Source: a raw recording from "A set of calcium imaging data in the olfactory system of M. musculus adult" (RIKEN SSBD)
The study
In vivo two-photon GCaMP imaging of sensory neurons, their axon terminals in olfactory bulb glomeruli, and mitral/tufted cells in living adult mice, comparing activity during nasal airflow (natural breathing, artificial sniffing or continuous flow) and during odors at several dilutions.

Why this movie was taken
It is one trial of many in that comparison, not chosen for what it shows. It films mitral/tufted cells in the olfactory bulb (dendrites in glomeruli, inferred). GCaMP variant is not recorded. Odor (octylamine 1:100) and continuous airflow in place of sniff pulses are inferred from file labels; the odor itself may be pulsed. Stimulus times are not recorded; onset near 54 s is only inferred from sampled trials of the series. Both panels show the same 509 x 24 µm strip. Top: fluorescence, gray, lightly smoothed, fixed contrast. Bottom: dF/F against the mean of 47-52 s, blurred 4 µm: black no change, red +30%, yellow +80%, white +150% or more, blue -25%, cyan -50%. 207 frames, 0.106 s apart, each the mean of 3 scans, cover 47.0-68.8 s of a 76 s recording. Detector offset was not subtracted, and motion and bleaching were not corrected, so tissue shifts can mimic signal changes.

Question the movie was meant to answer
Does fluorescence along the strip change during the odor trial under continuous airflow, and if so where, when and in which direction?

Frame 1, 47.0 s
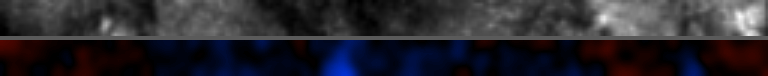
Mitral and tufted cells, the output neurons of the olfactory bulb, are at rest or only weakly fluctuating here, before the inferred odor onset. Each cell typically sends an apical dendrite into one glomerulus, where axons of sensory neurons sharing one odorant receptor release glutamate onto its tuft. Depolarization opens calcium channels and NMDA receptors, and GCaMP reports the calcium that enters. Periglomerular, short-axon and granule cells provide inhibition, so an odor can excite some glomerular outputs and suppress others. Sensory neurons in mice also respond to airflow pressure, so nasal flow alone can drive or pattern this circuit. Continuous flow removes the sniff pulses that normally package input, and the trial asks what octylamine adds to, or takes from, that background.

The resting fluorescence is uneven: brighter, textured patches tens of micrometers wide, probably dendritic neuropil of glomeruli, are separated by dim stretches that may be poorly labelled tissue or vessels. Against the 47-52 s mean, most of the strip lies near zero, with faint rises toward both ends and slight deficits between. The strongest dip, roughly a quarter below baseline, falls in a dim stretch, where a small tissue shift could produce it, so it is not yet evidence of inhibition.

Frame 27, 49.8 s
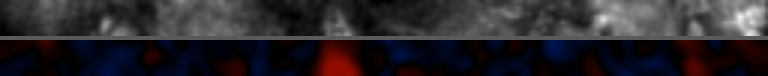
Before the inferred odor onset, one small structure is already switching between quiet and active states, probably from spontaneous or airflow-driven bursts of spikes. A wedge of finely textured neuropil about 25 µm wide, in the dim stretch, brightens to roughly 20-25% above its mean at 47.5 s, is still raised at 48.0 s, then falls 5-18% below it from 48.3 to 49.3 s. By 49.8 s it is up again, near 20%. The same bright points return in place while sharp features nearby stay put, which favours calcium entry into a dendritic tuft or a cell cut by the strip's edge over tissue movement. The 47.0 s dip was probably this structure's quiet state, measured against a mean that includes its bursts.

The broader patch beside it is not silent either. It rises to about 14% at 47.6 s, just after the wedge, and to about 9% at 48.7-48.8 s while the wedge is low, so the two need not share one rhythm but both have spontaneous activity. Elsewhere the mitral/tufted neuropil only flickers around baseline.

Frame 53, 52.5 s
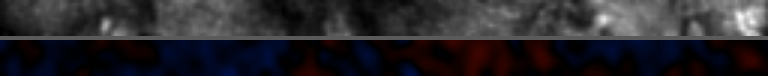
The wedge of neuropil fires another brief burst and the patch beside it briefly joins, while the rest of the mitral/tufted population stays near baseline, still before the inferred odor onset. The wedge is near 20% above its mean at 50.1 s, back at the mean by 50.3 s and below it from 51.3 s. It climbs again to roughly 20% at 52.1 s and is back down by 52.5 s.

A rise and fall within about half a second fits a short volley of spikes or synaptic input followed by calcium clearance, rather than sustained drive. With the earlier episodes, bursts recur about every 2.3 s. In bulb slices, mitral cells with fast inhibition and NMDA receptors blocked show slow depolarizations near 0.4 Hz (PMC5776129), a similar pace, so a local glomerular rhythm is possible. Focus shifts at the strip's edge remain possible, though nearby features hold steady.

The neighbouring patch reaches about 9% at 52.3-52.4 s, with one spot near 20%, as it did briefly near 47.6 and 48.7 s. These small bursts are the background any odor response must exceed.

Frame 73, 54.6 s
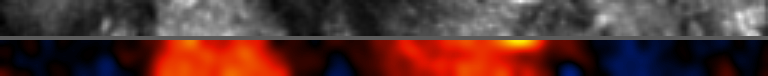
Two glomerular territories switch on almost together, the first response here that clearly exceeds the background and probably the arrival of octylamine. One fills a neuropil patch about 80-90 µm wide; the other spans roughly 110 µm beyond the bursting wedge and may hold more than one glomerulus. Both are near baseline at 54.5 s; one frame later, at 54.6 s, the first is nearly 40% above it and the second about 30%. A spot at the strip's edge, in the part of the second territory farthest from the first, already reaches about 80%, perhaps a cell body or thick dendrite.

Sensory axons probably release glutamate onto many tufts at once, and external tufted cells can amplify it. The first response stops at its patch's border while landmarks stay put, which argues against movement. An airflow change when the valve switches could contribute.

The wedge bursts to about 26% at 54.3 s, again about 2.3 s after its last burst, and is back near baseline at 54.6 s, so it is not recruited. The neuropil beyond the second territory is slightly low, but was already so before onset, so inhibition is unproven.

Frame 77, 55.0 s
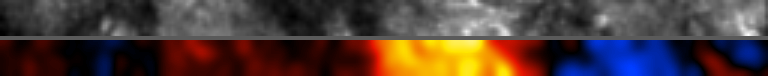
The two responding glomerular territories now part ways. The first peaks near 70% at 54.7 s, then falls to about a third by 54.9 s and 10% by 55.0 s. The second's main zone climbs to about 100% at 54.8-54.9 s, with a spot at the strip's edge above 150%, and is only starting to fall, still near 70%. Its adjoining part behaves differently again: the spot that led at 54.6 s is already fading by 54.8 s, so this span probably holds more than one glomerulus. Calcium lost this fast means spiking in the first territory had largely stopped by about 54.8 s, and that its GCaMP is fast enough to show it. A single fading odor pulse should release all of them together, so the differences probably reflect input timing, receptor affinity or stronger periglomerular inhibition of the first territory's tufts.

The neuropil beyond the second territory sinks steadily, from about 5% to 17% below baseline, while its bright landmarks hold still. This strengthens the case for inhibition, perhaps lateral, through short-axon or granule cells driven by the active glomeruli, although a slow focus drift remains possible.

The wedge stays just below its mean, between bursts.

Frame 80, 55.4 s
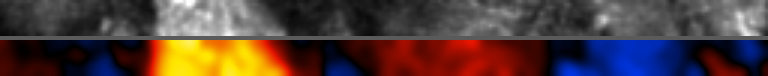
The first glomerular territory fires a second burst while the second is still clearing calcium, so their outputs now run out of phase. The first reaches baseline at 55.1 s, climbs to about 25% by 55.3 s and 70-75% at 55.4 s, filling the same sharply bounded neuropil. The second falls from about 70% to just under 20% without a new rise.

This weakens my earlier suggestion of low receptor affinity: the first territory's return matches its first response, so its silence was a pause. Its two peaks are about 0.6 s apart, fitting repeated odor pulses or a local burst-and-inhibition cycle. No such rhythm appears in this territory before onset, and a repeat trial shows a second burst at nearly the same moment, which favours a drive set by the stimulus.

The neuropil beyond the second territory stays low as that territory fades, easing from 17% to 10% below baseline and returning to about 16% as the first territory fires, so any inhibition outlasts the second's strongest drive; focus drift is not excluded. The wedge dips slightly below its mean, still between bursts.

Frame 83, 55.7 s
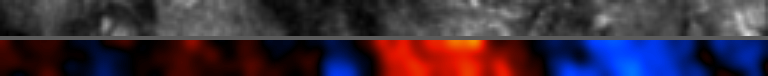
The second glomerular territory rises again just as the first shuts down, and a third group of tufts joins briefly. The first clears calcium from just above 70% at 55.4 s to roughly 30% at 55.6 s and near baseline at 55.7 s, as abruptly as before. The second rises from under 20% to about 36% by 55.6 s and is near 30% at 55.7 s, with a spot in its main zone near 60%.

The second territory's two peaks trail the first's by about 0.1 and 0.2 s, so a shared drive with a lag is possible. In a repeat trial, however, the first territory bursts at this moment while the second shows no clear second peak, so its rise may instead be a local burst. Its weaker return could reflect adaptation or inhibition left from its first burst.

The neuropil at the strip's near end rises to about 14% at 55.5-55.6 s, roughly 0.1 s after the first territory's peak, and is nearly quiet again by 55.7 s. This fits weaker, later input.

The neuropil beyond deepens to about 25% below baseline, deepest 0.2 s after the first territory's peak, with landmarks steady, consistent with lateral inhibition but not excluding focus drift. The wedge sinks to about 15% below its mean, still between bursts.

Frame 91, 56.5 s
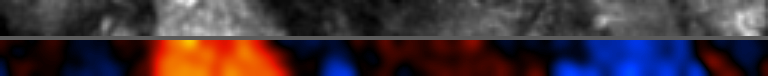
The glomerular circuit runs a third cycle and starts a fourth, paced by the first territory. Its calcium jumps from about 5% at 55.8 s to nearly 70% at 56.0 s, falls to a few percent by 56.3 s, then reaches about 45% at 56.5 s. Peaks now come roughly 0.6 s apart, fitting repeated drive from odor pulses, breathing-linked input or a network rhythm. The second territory climbs with it to about 33% at 56.0-56.1 s and fades to 5%, so its response stays far below its first, perhaps through adaptation or inhibition. The neuropil at the strip's near end again follows about 0.1 s behind, reaching about 22% at 56.1 s, its second clear rise.

The suppressed neuropil eases to about 15% below baseline between bursts and deepens to about 27% roughly 0.2 s after the first territory's peak. Slow focus drift alone would not do this, and the modulation stops at this patch's borders, which favours rhythmic inhibition over movement of the tissue. A raised streak beside a dip farther along does suggest slight displacement there.

The wedge recovers only to its mean at 56.0 s and is low again by 56.5 s.

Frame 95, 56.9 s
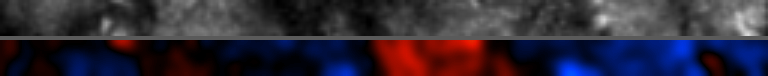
The first glomerular territory completes its fourth burst, and the near-end tufts follow it again. The first peaks near 60% at 56.6 s and is at baseline by 56.9 s. The near-end neuropil rises to about 24% at 56.7 s and is back by 56.9 s, trailing by about 0.1 s for a third successive cycle, so it is probably receiving a real, weaker and slightly delayed input.

The second territory behaves differently: it climbs to about 20% by 56.6-56.7 s and is still near 18% at 56.9 s, when the others are silent. Its activity now occupies a sharply bounded zone about 70 µm wide while the adjoining part has returned to baseline, supporting more than one glomerulus there.

The suppressed neuropil sinks to about 24% below baseline around the near-end peak, then eases to about 10% while the second territory stays active. This weakens my idea that the second territory drives its inhibition; a drive shared with the first territory is likelier. The wedge stays low, with no burst where its earlier spacing predicted one.

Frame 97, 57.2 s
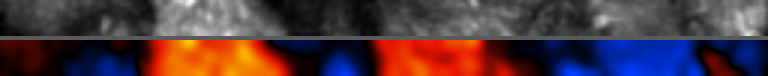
The first glomerular territory fires a fifth burst, about 0.6 s after the fourth, so the repeated drive continues, though its peaks are shrinking. Its calcium goes from baseline at 56.9 s to 15% at 57.1 s and about 50% at 57.2 s, across the same bounded neuropil; the earlier peaks were near 70%. Nearly the whole patch rises together, as expected if many tufts share input from the same sensory axons. The decline probably reflects adaptation of the sensory neurons or growing inhibition.

The second territory does not empty between bursts: its narrower zone holds near 20% through 57.1 s, then steps to about 34% as the first fires. This suggests prolonged input or local excitation bridging the gap. Its output is recovering while the first territory's weakens, so one common adaptation does not explain both.

The suppressed neuropil starts only about 10% low at 56.9-57.1 s, then drops to about 18% as the first territory fires, uniformly across its patch and with landmarks steady. That is consistent with inhibition renewed at each drive. The near end rises only slightly, and the wedge remains quiet.

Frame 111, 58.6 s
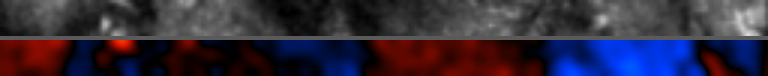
The repeated drive continues in the first territory, while the second surges and wanes on its own schedule. The first fires two more bursts, near 50% at 57.8 s and 43% at 58.4 s, returning to baseline at 58.1 s and 58.6 s. That fits the same roughly 0.6 s cycle.

The second territory climbs to about 55% at 57.7 s, with a spot at the strip's edge above 130%, so its earlier weakening was reversible. It overlaps the first territory's burst at 57.8 s, yet peaks again near 50% at 58.1 s while the first is silent, then drops to about 11% by 58.5-58.6 s. Its peaks are about 0.4 s apart and hold no fixed place in the first territory's cycle, which suggests bursts shaped by its own local excitation and inhibition rather than a delayed copy of the shared drive.

The near-end neuropil pulses to about 20% at 57.3, 57.9 and 58.5 s, each time roughly 0.1 s after the first territory. The suppressed neuropil deepens to about 25% below baseline at those same moments and eases to 10-14% just before each new burst. It therefore follows the shared cycle rather than the second territory, as expected for inhibition recruited with each drive. The wedge stays low.

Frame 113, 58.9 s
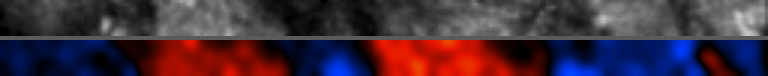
The second glomerular territory rises before the first, further evidence that it does not follow the shared rhythm. Its mitral/tufted tufts go from about 11% at 58.6 s to 19% at 58.7 s, while the first territory sits at or just below baseline, and reach nearly 30% by 58.9 s. The first then joins at about 17%, at its expected time, on the way to its next burst some 0.6 s after the last. The second's local excitation may be restarting, or its input may be slower and more prolonged.

The near-end neuropil loses the last of its rise by 58.7 s and dips about 5% below baseline, again active only briefly.

The suppressed neuropil recovers from about 23% to 9% below baseline by 58.7 s and stays about 11% low. It eases in this gap of every recent cycle, before the first territory fires, so the release probably reflects decay of the inhibition recruited by the previous drive rather than the second territory's rise. The raised streak beyond it barely changes, which makes movement a less likely cause of this recovery. The wedge stays low.

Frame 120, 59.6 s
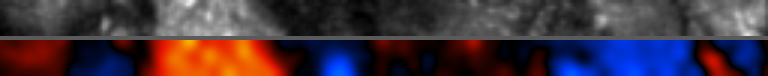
The first glomerular territory completes another burst and starts the next on its roughly 0.6 s cycle, while the second peaks once and goes quiet. The first climbs from about 17% at 58.9 s to nearly 50% at 59.0 s, is at baseline by 59.3 s, and is back near 45% at 59.6 s. Clearing within about 0.3 s of the peak is quick and implies that firing stops soon after each drive.

The second territory stays near 30%, peaks at about 42% at 59.2 s as the first empties, then fades to about 4% by 59.6 s, just as the first fires again. It therefore rose early and peaked late, which fits one long response or a local burst spanning a cycle, from slower input or local excitation.

The near-end neuropil trails again, near 20% at 59.1-59.2 s. The suppressed neuropil is about 24% below baseline at that moment, eases to 14% by 59.4 s, and deepens to about 21% at 59.6 s while the second territory is nearly silent. Its inhibition thus probably follows the drive shared with the first territory. The wedge stays low.

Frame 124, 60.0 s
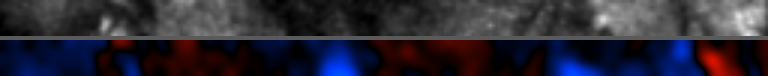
The circuit is in the gap between two drives, and the suppressed glomerular neuropil comes closer to baseline than it has since the opening response. The first territory's mitral/tufted tufts clear calcium from about 45% at 59.6 s to 28% at 59.7 s and 6% at 59.8 s, dip just below their mean at 59.9 s, then hover near it. The near-end neuropil again trails by about 0.1 s, peaking near 27% at 59.7 s before falling slightly below baseline by 60.0 s.

The suppressed neuropil is lowest, about 25% down, at that trailing peak. It then recovers to about 5% below baseline through most of its patch, while its edges stay 11-14% lower. The second territory remains within about 5% of baseline, so this release does not require its activity; inhibition probably decays as the common drive lapses. The neighbouring raised streak persists, so displacement explains this recovery poorly.

The second territory has not fired with this drive, as expected if its bursts are not tied to the cycle. The wedge stays low.

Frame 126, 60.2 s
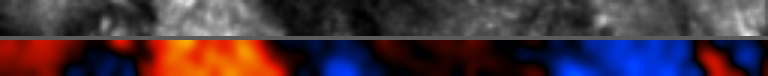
The shared drive returns on its roughly 0.6 s cycle, exciting two groups of tufts while the suppressed glomerular neuropil is pushed down again. This is the first territory's tenth burst: its mitral/tufted tufts jump from near baseline at 60.0 s to about 30% at 60.1 s and 45% at 60.2 s. Most of that rise takes one 0.1 s step across the whole patch, as expected from synchronous input. The near-end neuropil again lags by about 0.1 s, still at baseline at 60.1 s and near 18% at 60.2 s.

The suppressed neuropil falls from 5% below baseline to 15%, then 20%, already dropping in the first territory's first step. That timing supports fast inhibition recruited by the shared drive, though octylamine blocking this glomerulus's own receptor is another possibility. A decrease this deep also implies that its tufts held appreciable calcium at rest, probably from airflow-driven firing: in trials with pulsed airflow the same patch swings 15-20% either way with every sniff, before any odor. In other work, airflow drives sensory axons in about half of glomeruli (PMC13116878).

The second territory stays within 5% of baseline, and the wedge remains low.

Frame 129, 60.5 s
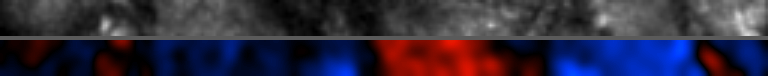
The second glomerular territory becomes active again as the first shuts down. Its mitral/tufted tufts are near baseline at 60.3 s, reach about 8% at 60.4 s and 19% at 60.5 s, across the same narrower zone as before. It was silent through the previous cycle, and its earlier rises fell at many different phases of the first territory's rhythm, so this is more likely a burst set by its own local circuit or slower input than a delayed answer to this drive.

The first territory falls from about 45% to 24% at 60.3 s, near 4% at 60.4 s and about 6% below its mean at 60.5 s. A similar small undershoot came before this burst, which suggests inhibition after each drive trims even its resting activity, though slight movement could contribute. The near-end neuropil peaks near 23% at 60.3 s and is about baseline by 60.5 s.

The suppressed neuropil deepens to about 25% below baseline at 60.3 s, again with the near-end peak, and eases only to 18% by 60.5 s. The wedge stays low.

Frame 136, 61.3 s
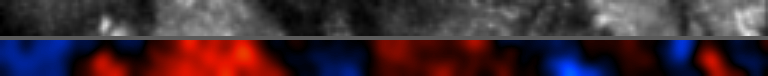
The 0.6 s drive stops: an eleventh burst, due near 60.8 s, does not come, and the circuit reorganizes. The first territory stays just below its mean through 60.7 s, then ramps smoothly to about 24% by 61.2-61.3 s. A repeat trial also stops after ten bursts and ramps at the same time, so the odor pulses probably ended here, although no valve time confirms it. The ramp suggests less synchronous firing or a gradual loss of inhibition.

The second territory fires alone, from about 12% at 60.8 s... its tufts go from 20% at 60.7 s to about 43% at 60.9-61.0 s, with a spot near 85%, and fall to 10% by 61.3 s. The near-end neuropil, which trailed every burst, instead sinks 12-15% below baseline, either post-odor suppression or loss of resting drive.

The core of the suppressed neuropil recovers from about 18% below baseline to its resting level by 61.2 s, while its edges stay low. Its release as the pulses end supports inhibition tied to them. A small bright structure between the near end and the first territory moves the other way from its odor-period dip to 15-20% above baseline, probably an off-response, though slight displacement could contribute. The wedge remains low.

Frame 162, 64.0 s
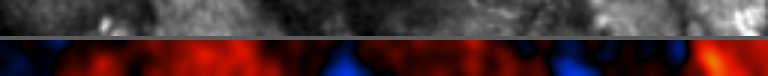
With the pulsed drive absent, the first glomerular territory holds a raised plateau while the second fires in brief bursts. The first territory's mitral/tufted calcium eases only from about 25% to 15-20% above baseline, without the deep troughs of its earlier bursts. This suggests desynchronised tonic firing, perhaps as post-burst inhibition weakens or odor lingers; a repeat trial shows the same plateau, so chance drift is unlikely to account for it.

The second territory is near baseline until 62.1 s, reaches about 27% at 62.7 s, falls to 4% by 63.1 s and returns to 23-27% at 63.4 and 63.8 s. The first territory does not follow.

The suppressed core stays near baseline, dipping only briefly to about 8%, which supports release from inhibition, and the near end climbs back toward baseline. The wedge rises just above its mean at 62.7 and 63.1 s, then drops again. The small bright structure beside the near end holds 20-25% above baseline, a sustained off-response or a displaced cell.

The far-end neuropil climbs from about 5% to 28% by 64.0 s. A repeat trial shows a rise at the same time, so it is linked to the trial, but late recruitment and stimulus-linked displacement both remain plausible.

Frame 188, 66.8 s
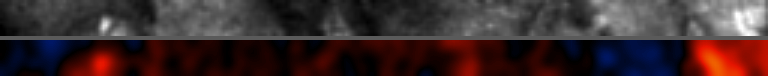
Tonic drive to the first glomerular territory fades while the second still produces small bursts. The first territory's mitral/tufted calcium slides from about 20% above baseline at 64.0 s to about 14% near 65 s and 3% by 66.8 s. Its earlier bursts cleared within a few tenths of a second, so this decline probably tracks waning firing or input rather than slow calcium removal. That fits odor clearing from the nose or sensory adaptation.

The second territory reaches 20-25% at 65.0 s and from 65.6 to 66.0 s, falling to 10% or less in between and at the end, with no matching rise in the first. The formerly suppressed neuropil stays within about 10% of baseline, lowest at 64.8, 65.7 and 66.7 s, so strong inhibition has not returned.

The wedge fires a burst of about 15% at 64.8 s, lasting a few tenths of a second and nearly as large as those before the odor, and returns to about its mean at 66.8 s. Its spontaneous bursting is probably resuming.

The far end stays raised and creeps upward, from 20-25% near 65 s to around 30% or more after 66 s. So slow and steady a climb, without bursts, leaves displacement or focus drift as likely as recruitment.

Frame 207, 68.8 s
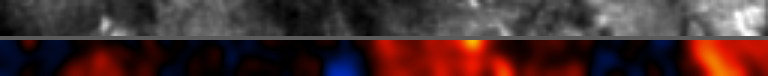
The second glomerular territory surges on its own, in bursts of growing strength, so only the first territory is winding down. Its mitral/tufted calcium rises briefly to about 20% at 67.0 s, jumps to about 40% at 67.5-67.6 s with a spot near 90%, and drops to about 22% at 67.8 s. It then climbs to 45% by 68.3 s and just over 50% at 68.5-68.6 s, with the spot near 135% and branching processes bright, before falling back to 22% by 68.8 s. Repeated bursts with incomplete clearing between them suggest local regenerative excitation, as external tufted cells could provide.

The first territory stays within about 10% of baseline, so a drive common to both is unlikely. Release from inhibition or an odor-offset response could also explain the surge. A repeat trial shows late bursts in this territory too, at different moments, which favours activity generated by its own circuit over a timed external event.

The formerly suppressed neuropil dips only 7-8% at 67.5 and 68.1 s and is near baseline at the 68.5 s peak, so this surge does not restore its strong inhibition. The wedge rises to about 10% at 67.5 s and is then mostly low, and the far end stays about 30% raised, which still fits displacement.

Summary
Mitral and tufted cells combine sensory input to their glomeruli with local inhibition, and GCaMP reports the calcium entering their dendrites. From 47 to 54.3 s most neuropil stayed near baseline, while a small wedge burst about every 2.3 s and the patch beside it rose weakly. At 54.6 s two glomerular territories switched on together. The first then fired ten sharply bounded bursts, 0.60 s apart, until 60.2 s, its peaks declining from about 70% to 45% and largely clearing between. The near-end neuropil followed each burst from the second on by about 0.1 s, at 15-27%. A further territory fell on average nearly 20% below baseline, deepest (about 25%) about 0.1 s after each burst of the first. The second reached about 100% at 54.8-54.9 s, then burst irregularly, unrelated to the 0.6 s cycle. After the tenth burst the rhythm stopped: the first territory ramped to a 25% plateau and faded by 66.8 s, the suppressed core recovered by 61.2 s, the near end dipped, and the second kept bursting, to just over 50% at 68.5 s.

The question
Yes: fluorescence changes in both directions, at separate places along the strip. Two territories rise from 54.6 s and the near end from about 55.5 s; 55.4 s and 60.2 s show the first high beside a depressed neighbour. The decrease runs from about 55 to 60.5 s. It is confined to one patch and repeats at every cycle, so movement is an unlikely cause. A repeat trial under continuous airflow reproduces the ten bursts, the near-end lag and the decrease. In two trials with periodic airflow, the patch that falls here instead rises with the odor, so the direction of its response depends on the airflow.

The far-end rise also recurs in the repeat trial but cannot be separated from displacement. Without valve times or a blank trial, the ten bursts are only probably odor pulses, and octylamine cannot be cleanly separated from the airflow change of the valve.

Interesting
1. The two excited territories share an onset but not later timing. The 0.6 s cycle explains nearly all of the first's fluctuation and almost none of the second's, whose bursts also differ between repeat trials. The second probably escapes into locally generated bursting. I am confident of the difference, unsure of the cause. Imaging sensory terminals and mitral/tufted dendrites together would separate input from circuit effects.

2. The suppressed territory is airflow-sensitive: under periodic airflow it swings 15-20% with each sniff before odor. Odor may therefore remove activity that continuous flow sustains, through lateral inhibition or by blocking its receptor in the nose. In other work about a third of mitral/tufted cells show odor-evoked suppression of ongoing activity, and seeing it with GCaMP depends on baseline firing (PMC6597857). I am confident of the suppression, unsure of its route. Terminal imaging and local GABA-receptor block would decide.

3. The wedge's bursts largely stop during the odor and one returns at 64.8 s. Its mean falls and its fluctuations shrink in all four trials examined, so the quieting is probably real, perhaps odor-recruited inhibition of a spontaneous burster. Its rhythm is irregular in the other trials, and it lies at the strip's edge. Blank trials and targeted recordings would test it.

